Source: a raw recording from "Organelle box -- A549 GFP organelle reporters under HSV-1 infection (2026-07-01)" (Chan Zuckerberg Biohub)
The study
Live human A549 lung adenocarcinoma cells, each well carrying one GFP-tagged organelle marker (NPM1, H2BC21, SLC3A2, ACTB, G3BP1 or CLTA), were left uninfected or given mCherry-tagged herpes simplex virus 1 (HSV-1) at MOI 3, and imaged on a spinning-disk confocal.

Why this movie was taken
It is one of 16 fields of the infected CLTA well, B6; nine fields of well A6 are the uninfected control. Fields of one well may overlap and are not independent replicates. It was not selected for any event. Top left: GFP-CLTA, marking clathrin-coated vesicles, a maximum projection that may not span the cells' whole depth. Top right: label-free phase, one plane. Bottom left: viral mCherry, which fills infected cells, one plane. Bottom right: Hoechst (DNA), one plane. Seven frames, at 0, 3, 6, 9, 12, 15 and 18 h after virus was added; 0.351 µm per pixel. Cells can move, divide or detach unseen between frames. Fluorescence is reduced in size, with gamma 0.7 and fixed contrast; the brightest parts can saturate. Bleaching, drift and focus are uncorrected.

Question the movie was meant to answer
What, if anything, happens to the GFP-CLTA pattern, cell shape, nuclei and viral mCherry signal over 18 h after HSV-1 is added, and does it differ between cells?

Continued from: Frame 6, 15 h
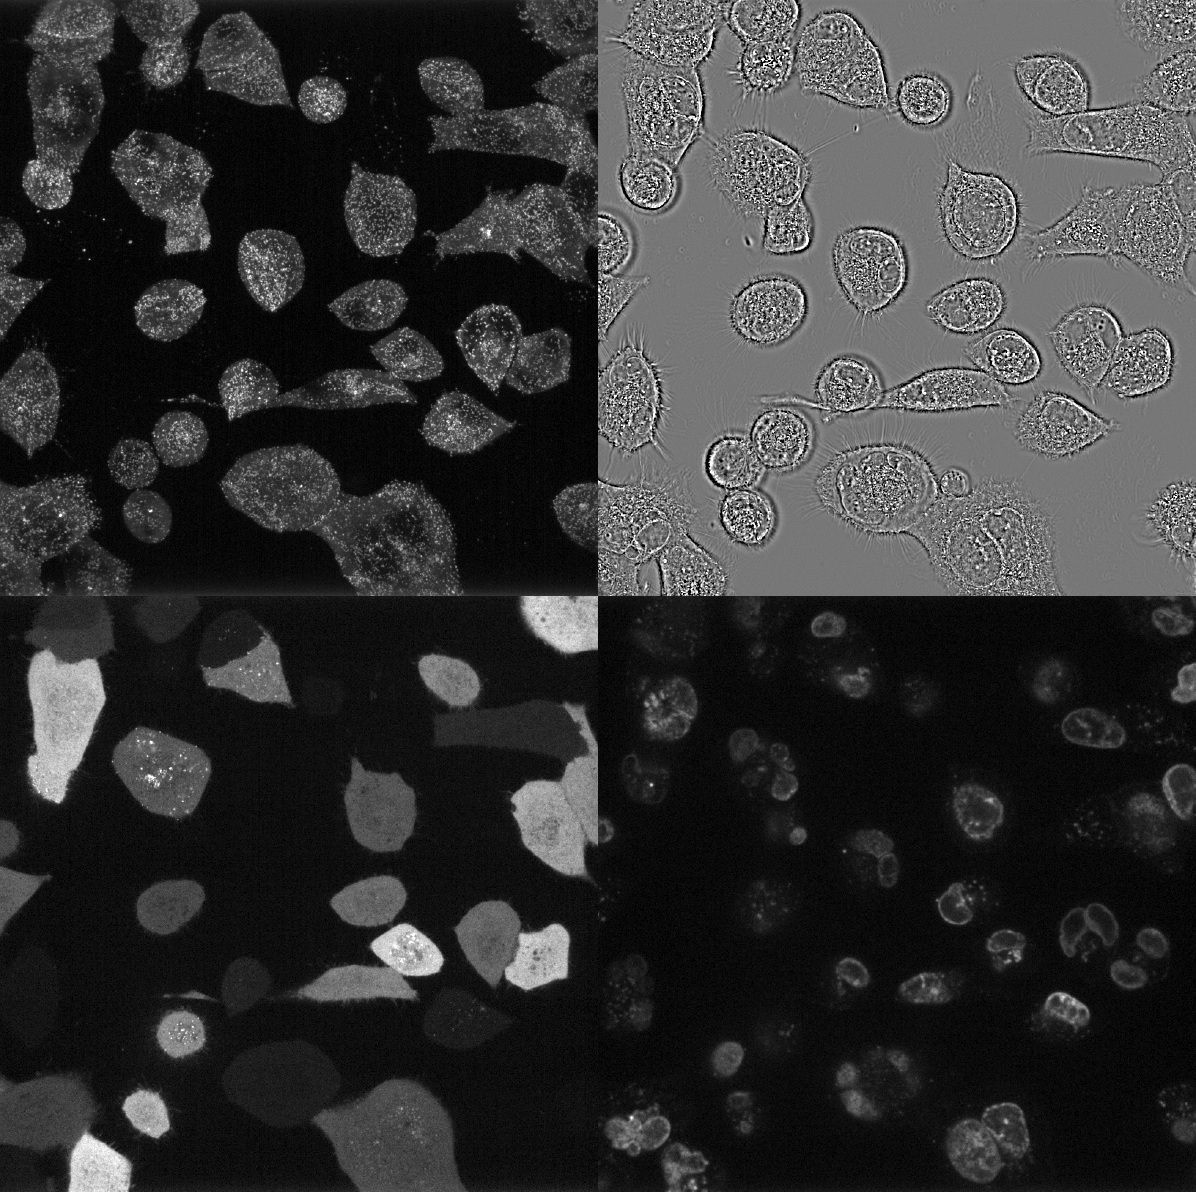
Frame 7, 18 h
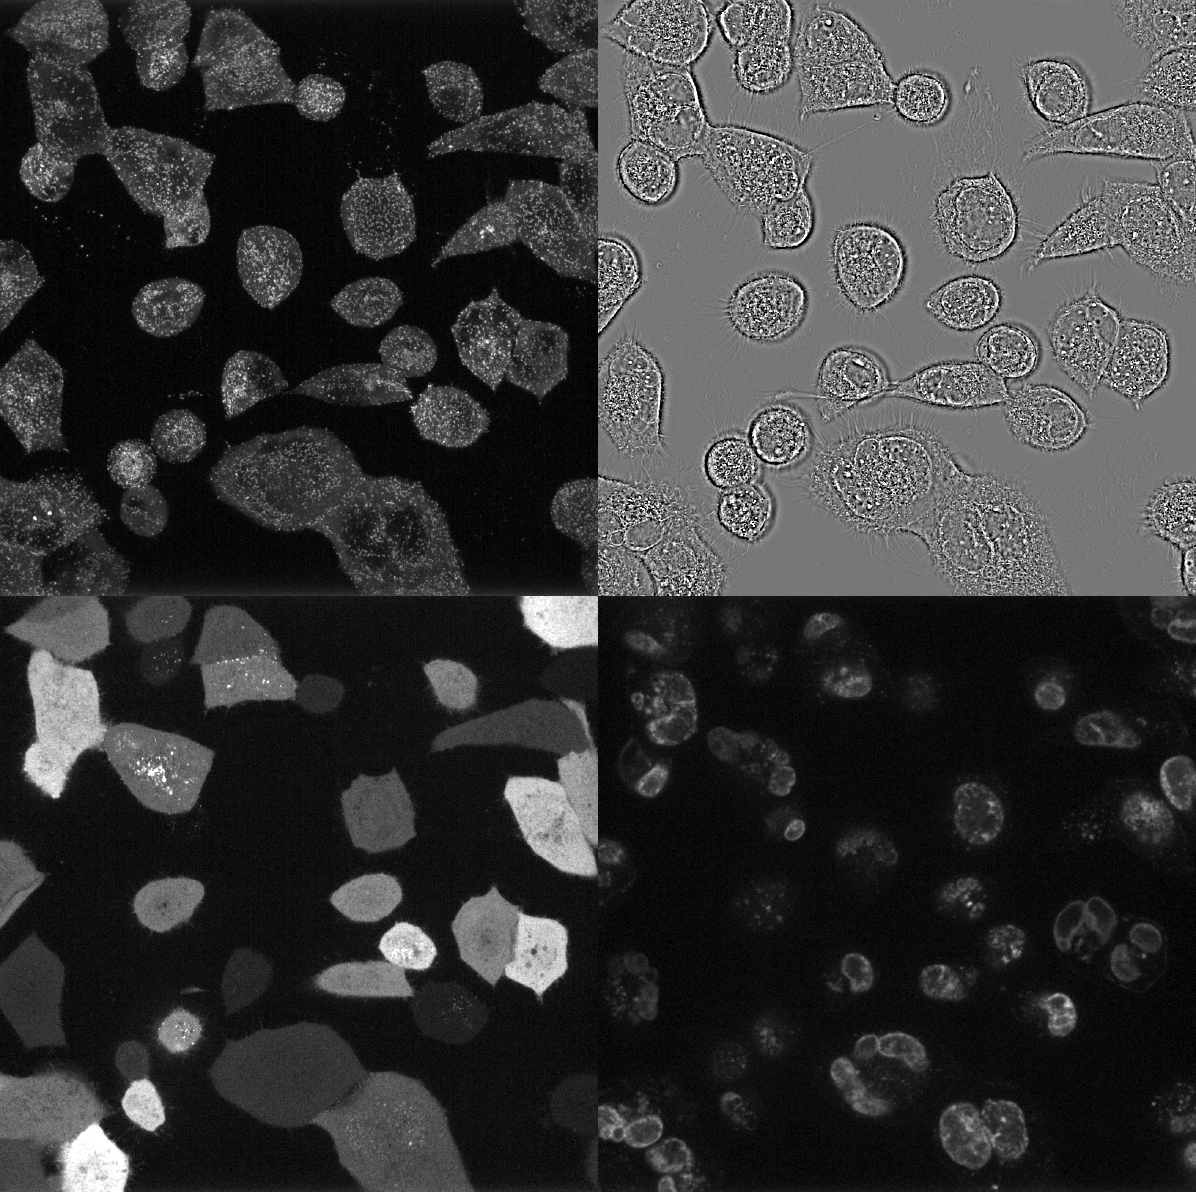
Viral expression keeps recruiting late starters. The uppermost-left cell and its neighbours along the top edge gain mCherry, one cell of the lower-left compact trio and the upper-right cell that had blebbed at 12 h turn faintly positive, and about 95% of the cell-covered area is now above background. Slow early infection or spread of progeny virus could explain these late cells; the movie cannot separate them.

mCherry puncta multiply in the broad upper-left cell, but also occur in very faint cells. High expression alone therefore does not explain them; lysosomal autofluorescence or engulfed material is also possible.

The former spindle cell has withdrawn its remaining tip, and the fibres and clathrin puncta it left at 15 h stay in place on the substrate, probably in shed membrane. Its mCherry has stopped rising. The small, very bright central cell also rounds, yet the large faint lower cell keeps spreading, so shape changes remain cell-specific.

Clathrin puncta persist even in strongly positive cells, arguing against wholesale coat loss by 18 h. The right-hand background cell keeps a compact cluster, while the brightening lower-left cell has only isolated bright spots, so cluster loss goes broadly with infection, although several clusters also faded before reporter appeared. Rimmed nuclei persist in several positive cells.

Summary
HSV-1 delivers its genome to the nucleus, where it drives viral gene expression; clathrin coats meanwhile serve endocytosis and TGN/endosome sorting. At 0 h the A549 cells form a flat, patchy sheet with scattered clathrin puncta, frequent juxtanuclear clusters and no viral mCherry. Many nuclei are already lobed or fragmented. Between 3 and 6 h many cells retract, leaving gaps and retraction fibres, while mCherry is barely detectable in a few; cell cover falls from about 87% to 71%, then to under half by 12 h. mCherry is above background over about 35% of the cell-covered area at 9 h, 66% at 12 h and 95% at 18 h, at very uneven levels. Rimmed nuclei with dark interiors appear from 9 h and become commoner in positive cells, consistent with viral replication compartments displacing chromatin. Distinct clathrin clusters fall from 23 to about 6, but puncta persist even in strongly positive cells. Most cells end compact, though some respread and one blebbing cell recovers, so these changes are not always terminal. Many cells survive to 18 h, and widespread lysis is not evident.

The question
The movie, read beside uninfected fields, largely answers it. Viral expression begins by 6 to 9 h and differs strongly between cells. In three fields of the uninfected well, cells stay flat and fill in to 90% cover or more, keep dividing, keep 18 to 31 clathrin clusters per field and show no mCherry or conspicuous hollow nuclei. Two other fields of the infected well repeat the retraction, the cluster loss and the rimmed nuclei. Retraction, cluster loss and nuclear rimming are therefore associated with virus exposure, with the caveat that this compares one well with one well. HSV-1 is known to disperse the Golgi in epithelial cells and neurons (PMC5572415), which fits the cluster loss, but rounding also blurs clusters in projection. Cell by cell the match is loose: retraction and cluster loss often precede visible mCherry. Hoechst fades in both wells, faster in the infected one, and a single plane limits the nuclear reading.

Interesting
1. Many cells retract by 6 h while mCherry is at background, in all three infected fields and none of the three uninfected ones. Early viral proteins, a response to virus binding or something in the inoculum could explain this; light and culture alone are unlikely. I am confident of the order, not the cause. Compare UV-inactivated virus and mock inoculum, staining for the immediate-early protein ICP4.

2. Early reporter onset does not ensure high expression: the spindle cell is positive by 6 h, doubles between 9 and 12 h and then stays level, whereas a small central cell rises about thirtyfold from 9 to 15 h, to over three times the spindle cell's level. Genome number, promoter silencing or cell condition could set the plateau. I am fairly sure of the difference, given the single plane. Track cells more often and count viral genomes by FISH.

3. Clathrin puncta remain on the substrate where the spindle cell withdrew (15 and 18 h). They may be adhesive clathrin lattices or vesicles in broken retraction fibres, which other migrating cells leave as footprints (PMC10920918). Similar puncta lie on bare substrate at 0 h, so infection is not required. I am confident of their presence, not their identity. Label AP-2, integrin αvβ5 and membrane, using TIRF, with and without virus.

